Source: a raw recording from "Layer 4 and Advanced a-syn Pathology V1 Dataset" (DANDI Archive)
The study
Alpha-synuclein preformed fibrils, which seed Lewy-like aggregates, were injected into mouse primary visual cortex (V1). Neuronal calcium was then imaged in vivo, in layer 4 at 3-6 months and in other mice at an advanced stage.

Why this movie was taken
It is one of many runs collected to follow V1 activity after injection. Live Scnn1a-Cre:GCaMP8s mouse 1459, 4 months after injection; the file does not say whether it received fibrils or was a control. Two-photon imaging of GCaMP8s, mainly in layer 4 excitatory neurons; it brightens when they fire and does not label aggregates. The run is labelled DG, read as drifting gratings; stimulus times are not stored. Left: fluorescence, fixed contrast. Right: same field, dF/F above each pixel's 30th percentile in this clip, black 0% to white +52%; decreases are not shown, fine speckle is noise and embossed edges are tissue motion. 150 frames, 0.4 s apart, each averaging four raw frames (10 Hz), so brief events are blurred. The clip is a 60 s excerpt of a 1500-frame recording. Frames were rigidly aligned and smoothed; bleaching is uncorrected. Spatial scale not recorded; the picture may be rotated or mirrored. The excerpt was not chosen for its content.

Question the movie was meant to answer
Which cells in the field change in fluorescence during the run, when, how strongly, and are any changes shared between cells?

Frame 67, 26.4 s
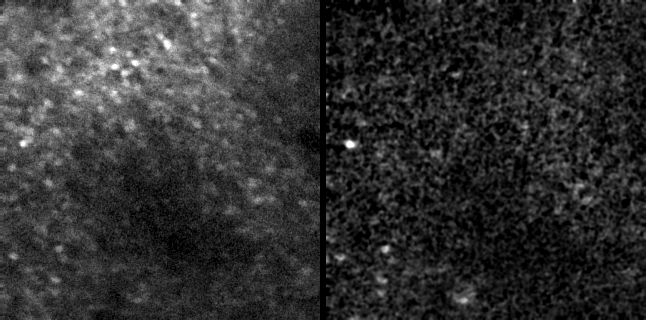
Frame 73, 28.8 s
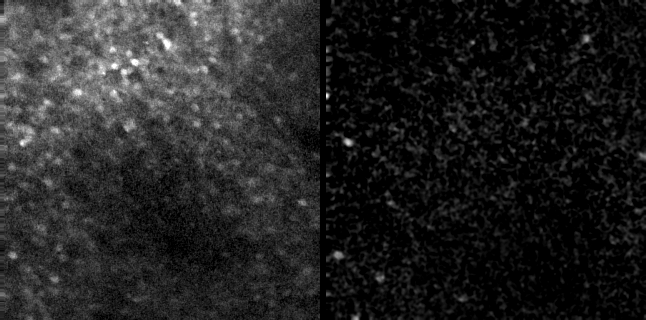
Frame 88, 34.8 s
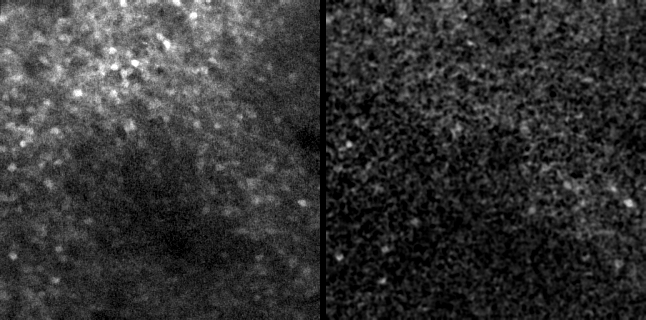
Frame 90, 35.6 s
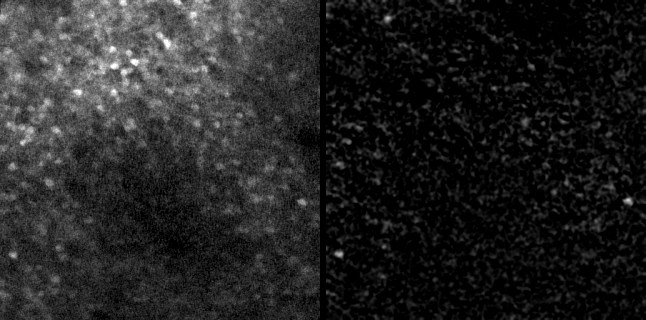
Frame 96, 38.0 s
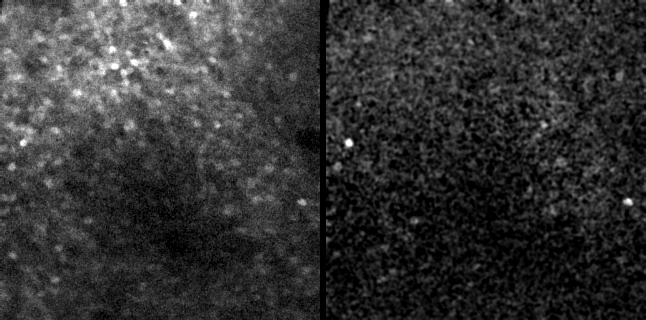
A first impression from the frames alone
The flank neuron restarts at one phase of the 4 s rhythm, near the field-wide trough and ahead of the neuropil peak. Seen: its clear switch-ons come at 24.4, 37.2, 44.8 and 56.8 s, spaced 12.8, 7.6 and 12.0 s, close to multiples of 4 s. Folded on 4 s they fall between about 0.4 and 1.2 s, whereas most field-wide peaks fall near 2.4 to 2.8 s. At 37.2, 44.8 and 56.8 s the tissue around it is almost dark. Inference: the cell may not be independent of the rhythm, as the notes imply, but gated by it at an early or opposite phase. It could respond to grating onset before slower neuropil builds, or to the blank or grating offset. Only four events, chosen after viewing, so chance is not excluded.

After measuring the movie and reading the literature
One neuron restarts early in shared 4-second rhythm
One visual-cortex neuron that switched on part-way through the clip restarted four times early in a 4-second cycle shared by the field, about 0.6 s ahead of the field average, which is most simply explained as ordinary firing to a repeating visual stimulus, though four events in one cell leave chance open.

Untested first: stimulus times and the full recording are not available, so neither the cause of the rhythm nor onset versus offset can be settled. What follows concerns one cell, four restarts and nine cycles.

A neuron at the left of the field is nearly silent for 24 s, then jumps to 50-60% above baseline and stays partly elevated. It then falls and restarts. A threshold detector returns the reader's four times exactly, 24.4, 37.2, 44.8 and 56.8 s. The events are soma-sized, and persist in pixels that never clip.

The shared rhythm is real. The field peaks in power at 4.0 s, and a 4 s component appears in five of five other movies. Twenty-five of 80 cell regions here pass a test at 4 s that no more than two pass at seven control frequencies. In three of three runs of this mouse the field peaks at the same phase from recording start, which favours an external clock; the three other mice each have a different phase, so a common schedule is not shown.

The neuron's late trace follows 4 s better than slow random fluctuations would. Its folded peak leads the field by 0.59 s, in eight of nine cycles, and comparing rise with rise gives 0.98 s, range 0.43-1.58 s. Averaging, clipping, motion and neuropil subtraction do not create the lead, but it is only one to two averaged frames.

Several measurements weaken the finding. The four restart cycles carry most of the modulation, 0.179 against 0.045 in the other five. With a lower threshold the phase clustering is no longer significant. The other cells' onsets in this movie are not clustered. One restart, at 24.4 s, is not near a field trough.

'Opposite phase' fails: cell and field rise together, correlation 0.53 with the field 0.8 s later. The dark surround mostly reflects comparing the cell's onset with the field's peak.

The cell is the earliest of 25 in its field, and the only one of 53 in this mouse's three runs to lead by 0.59 s or more. Ten such cells occur in two other mice, none in the remaining movies. So it is early, but not shown to be a class.

I put ordinary stimulus-driven firing with uneven gain at 65% and chance at 20%. Layer 4 cells mostly respond to gratings, and neuropil is known to be more reliable than single cells. The switch-on at 24 s is unexplained. Nothing here bears on synuclein, because treatment and aggregates are unknown.

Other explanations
1. Chance alignment of a bursty cell, about 20%. For: 4 events, p 0.02-0.03 uncorrected, cell chosen for salience; weaker at the low threshold; only 2 of 5 screenable cells here are clustered. Against: AR(1) test, 8 of 9 cycles leading, and the five non-restart cycles alone still lead by 0.76 s, though weakly modulated.

2. Offset, blank or rebound response, about 10%. For: no stimulus times. Against: the cell is near in phase with the field, not antiphase; if the field responds to onset, so most likely does the cell.

3. Special gate or distinct early class, perhaps pathology-related, about 3%. For: it is the only 1 of 25 4 s cells here, and 1 of 53 over three runs of this mouse, that leads by at least 0.59 s. Against: 3 of 25 here lead by at least 0.4 s on a continuous spread; 10 such cells in two other mice; treatment unknown and aggregates unlabelled.

4. Processing artefact, about 2%. Averaging four frames blurs onsets by up to 0.4 s, so the lead is only 1-2 frames; it cannot by itself put one cell ahead of pixels in the same frames. Line-scan delay within a 0.1 s frame is too small. The 60 s excerpt holds exactly 15 cycles, which sharpens the 4.0 s bin, but fine scans still give 3.96-4.06 s in all six movies. Aliased breathing or pulse could in principle give a slow field rhythm, but not at about 4.0 s in six movies. Clipping, motion (at most 0.25 px) and neuropil subtraction were tested and do not produce it.

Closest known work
Nearest opened: PMC5519560 (passages). V1 neuropil responds to moving gratings strongly, coherently and more reliably than neighbouring somata. Same: coherent field signal with unreliable single cells. Differs: layer 2/3, OGB/GCaMP6s, 600 ms stimuli; I found no cell-leads-neuropil delay in the passages read. It warns that over-correction delays cell peaks, the reverse of this. Left as new: only one cell's 0.6 s lead, without stimulus times.

PMC7092962 (opened, passages): about 90% of layer 4 cells respond to drifting gratings. Same: grating-driven layer 4 firing expected. Differs: not about timing against neuropil.
PMC8643497 (opened, passages): synuclein seeding and cortical dysfunction; the visual/grating hits were references, nothing on this.
PMC6971207 and PMC4537103: search openings only; layer 4 plasticity with phase-reversing gratings, and rebound depolarization after flashes, a lead for the offset rival.

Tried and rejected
Rejected: antiphase; neuropil subtraction, clipping, motion or a single cycle as the source of the lead.
Tested 12 s instead of 4 s: weaker, 0.060 against 0.102; 6.3 s comes close at 0.086.
Co-restarting partners within 0.4 s: 0, 1, 0, 3, 0 cells, so no ensemble.
Onset clustering of other cells: not significant in this movie, rec_16239239 or rec_16238772; p=0.03 in rec_16239233; clear in rec_16239272 (R=0.57) and rec_16239293 (R=0.31), so the detector finds locking where strong. These p-values treat onsets as independent and are optimistic.
Cells with at least 3 onsets: 12 of 61 clustered at p<0.05 against about 3 expected, but 7 of the 12 come from one movie (rec_16238772) and two movies have none.
Field matching to the other mouse 1459 runs failed (peak correlation about 0.1).
Corrected from my first draft: leads of this size occur in 2 of 5 other movies, not 4.

